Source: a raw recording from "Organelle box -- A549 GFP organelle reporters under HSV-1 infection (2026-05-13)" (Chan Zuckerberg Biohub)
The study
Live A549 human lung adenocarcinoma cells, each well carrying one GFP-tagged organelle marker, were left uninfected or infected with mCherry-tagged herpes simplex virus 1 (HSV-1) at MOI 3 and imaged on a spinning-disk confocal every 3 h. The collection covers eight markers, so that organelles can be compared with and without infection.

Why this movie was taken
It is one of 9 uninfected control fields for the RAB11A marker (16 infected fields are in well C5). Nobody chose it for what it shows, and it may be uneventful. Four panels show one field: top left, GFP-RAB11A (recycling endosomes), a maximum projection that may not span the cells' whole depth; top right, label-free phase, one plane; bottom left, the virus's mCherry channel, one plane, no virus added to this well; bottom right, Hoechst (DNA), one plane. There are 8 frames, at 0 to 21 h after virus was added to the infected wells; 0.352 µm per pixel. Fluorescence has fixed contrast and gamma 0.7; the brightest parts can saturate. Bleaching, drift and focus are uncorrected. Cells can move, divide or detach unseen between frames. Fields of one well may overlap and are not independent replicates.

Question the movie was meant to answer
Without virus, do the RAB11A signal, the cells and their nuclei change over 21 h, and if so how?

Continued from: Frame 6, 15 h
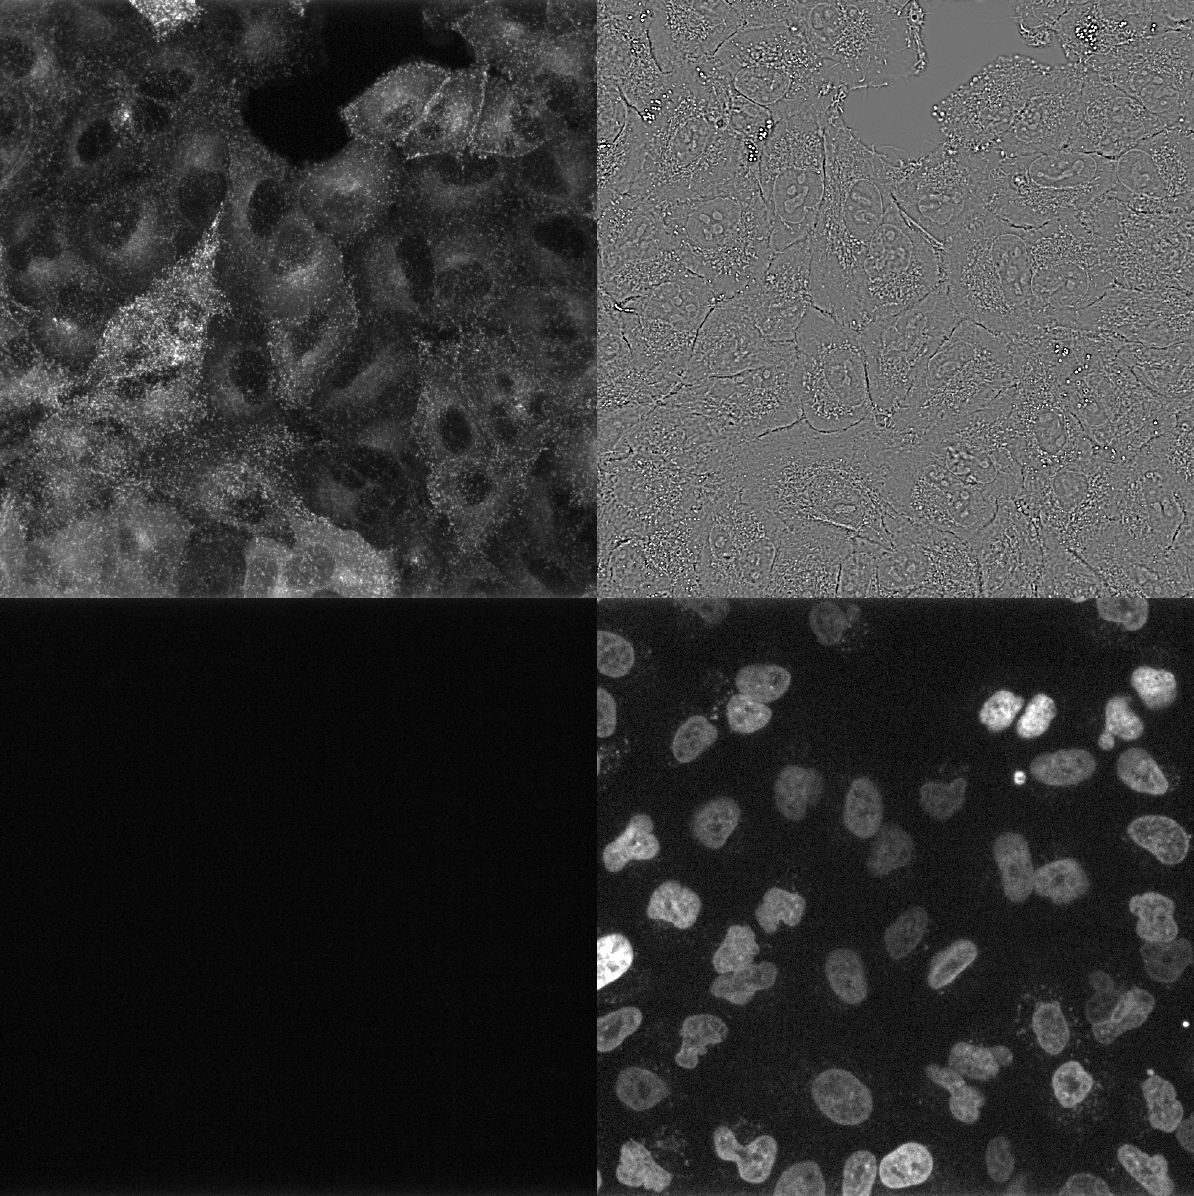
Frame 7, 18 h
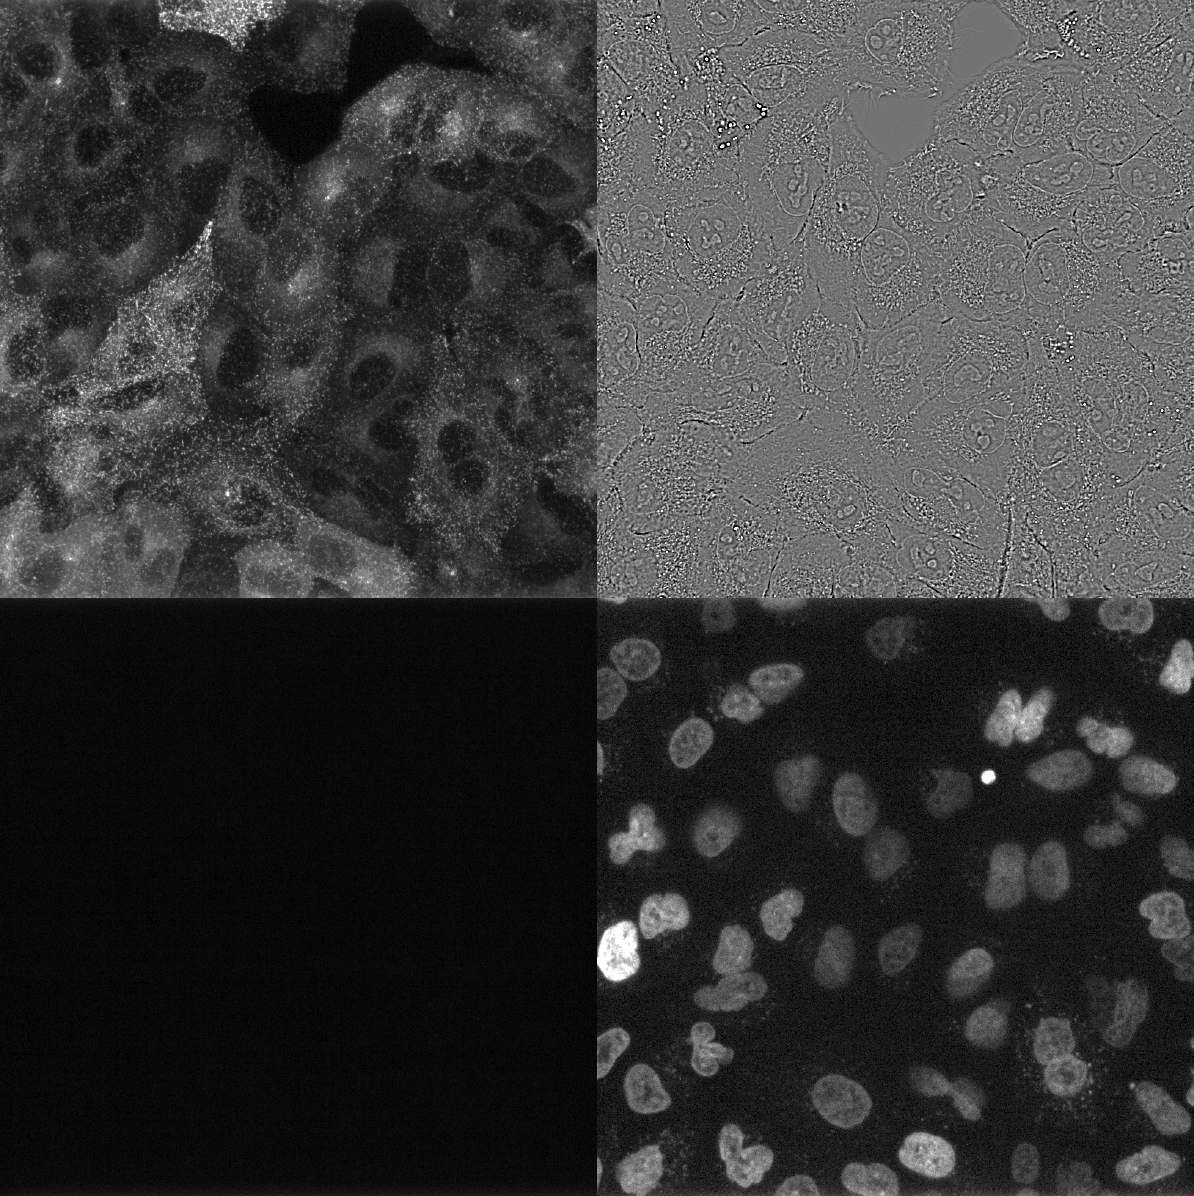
The uninfected sheet keeps closing its last gap while recently divided cells re-form an interphase layout. The cell above the notch has migrated into it and spread a lamella, carrying its nucleus about 22 µm along and narrowing the opening almost to a neck between two bare pockets.

Beside the notch, the compact sister nuclei have elongated and dimmed, with some enlargement, consistent with post-mitotic decondensation. Their sharp RAB11A-lined borders have softened, and a bright juxtanuclear RAB11A patch is now visible, suggesting that the recycling compartment has regathered.

At lower centre, the two products of the recent division have moved from about 14 to about 27 µm apart, so they now look like two cells. One has a rounded nucleus. The other holds two nuclear lobes joined at a narrow waist, either one dumbbell-shaped nucleus or two touching ones, so the division may have packaged its chromosomes unevenly. On the right, smaller, lobed nuclei near the former site of a large oval one may mark another division.

Juxtanuclear RAB11A foci stand out again in several cells, so the earlier fading was local and probably reversible or focus-related. One intensely Hoechst-positive body persists, probably a dead-cell remnant; the virus channel stays dark.

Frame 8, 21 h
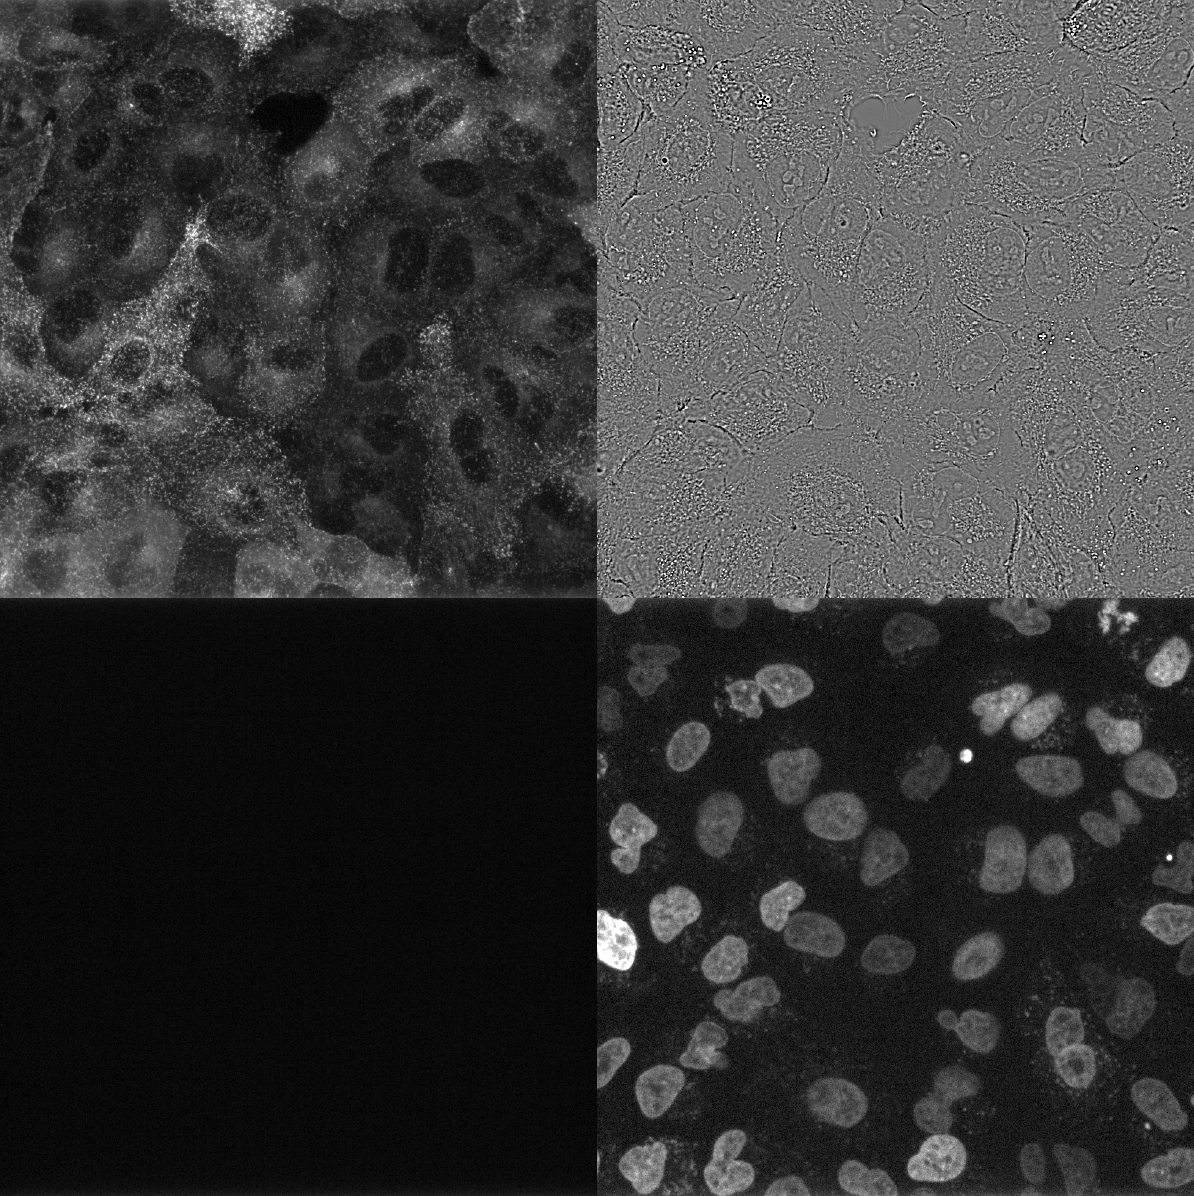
The uninfected sheet has almost finished closing, and its cells are still dividing. Cells have covered the upper pocket of the notch; the remaining hole is about 350 µm², against roughly 1,300 µm² of open substrate 3 h earlier. At the upper right, a cell has entered mitosis: ragged, condensed chromosomes lie at the site of a lobed interphase nucleus, probably in prometaphase. Its body has rounded and most of its RAB11A is hazy, but a short bright streak of RAB11A lies between the two chromosome masses. In other cells Rab11 endosomes carry spindle-pole components in mitosis (PMC4646951), so this could be a spindle-pole pool; an overlying cell border would look similar.

Beside the notch, the sister nuclei have moved slightly apart, with a RAB11A patch close by. At lower centre, the two division products stay about 25 µm apart, which fits completed cytokinesis. One nucleus now shows a small bud or micronucleus, and the other remains two joined or overlapping lobes, so both daughters may carry missegregated or unevenly packaged chromatin. A nucleus at upper left has become small and ragged, which may be early death or deformation by the surrounding vesicles.

The bright, tapered cell has narrowed, concentrating RAB11A at its tip. Over 21 h, RAB11A has changed locally with division and migration, without a lasting sheet-wide shift in its pattern. The virus channel stays dark.

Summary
These uninfected A549 cells kept dividing and migrating until they had nearly closed the sheet: cover rose from about 76% to 99% of the field. Nuclei in view rose from about 40 to nearly 60, through division and some immigration. Condensed mitotic chromosomes appeared at 0, 6 and 21 h; other divisions were inferred from pairs of half-sized nuclei. Clearest were two neighbours beside the notch that both divided between 12 and 15 h; their nuclei had touched at 0 h, so they were probably sisters. Cells sealed the inner gap by 9 h, and by 21 h one small hole remained at the upper notch.

In other cells, RAB11A directs vesicles that return internalised receptors and integrins to the surface, which could support this spreading. Here it marked scattered carriers and, in many cells, a juxtanuclear compartment. The mitotic cells at 0 and 6 h lacked a clear patch; the one at 21 h had a short RAB11A streak between its chromosome masses. Just after mitosis, RAB11A gathered on the outer faces of one sister pair (0 h), between another (9 h), and along sharp borders at 15 h, which softened by 18 h as a juxtanuclear patch appeared. The bright cell on the left narrowed from 12 h, with RAB11A concentrated at its tip by 21 h.

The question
Partly answered. Cells became more numerous and crowded, and nuclei changed mainly with division: condensation (0, 6, 21 h), compact sisters (0, 15 h), then enlargement. RAB11A kept its punctate and juxtanuclear pattern overall, with local changes in dividing and migrating cells. Its mean signal per covered area fell about 27%, mostly by 9 h, and typical nuclear Hoechst signal about halved, mostly by 12 h. Two other uninfected fields of this well lost 25–28% of RAB11A signal, and one infected field about 29%, so the fall is not peculiar to this field. Bleaching, dye dilution, spreading or focus could cause it, so I cannot call it lower RAB11A abundance. The virus channel stayed at background, while in that infected field it rose strongly and cells retracted. Three-hour gaps leave lineages uncertain, and none of this measures recycling rate.

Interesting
1. Bright cells differ in RAB11A state: the left cell is densely punctate, while cells at the lower edge are hazier (0–21 h). Membrane-bound and cytosolic fractions may differ, or cell thickness may blur the vesicles. The contrast is clear, its cause uncertain. Transferrin pulse-chase, z-stacks and FRAP would test it.

2. Small extranuclear Hoechst puncta surround several nuclei, at right by 6 h and more widely by 21 h. Dye in lysosomes, mitochondrial DNA, nuclear debris or mycoplasma could explain them. I am fairly sure of the puncta, not their identity. LysoTracker, a mitochondrial DNA stain, mycoplasma PCR and a Hoechst-free control would help.

3. The division at lower centre looks abnormal: at 15 h it left a lobed nucleus with a small bud and a dumbbell-shaped body, and by 18–21 h these lay about 25 µm apart, one budded at 21 h and the other still two-lobed. Separation argues against failed cytokinesis of the whole pair; chromosome missegregation, or a three-way division leaving two nuclei in one cell, is possible. Confidence in the shapes is good, in the cause low. Imaging every 5 min with membrane and histone markers, at lower Hoechst dose, would test this.

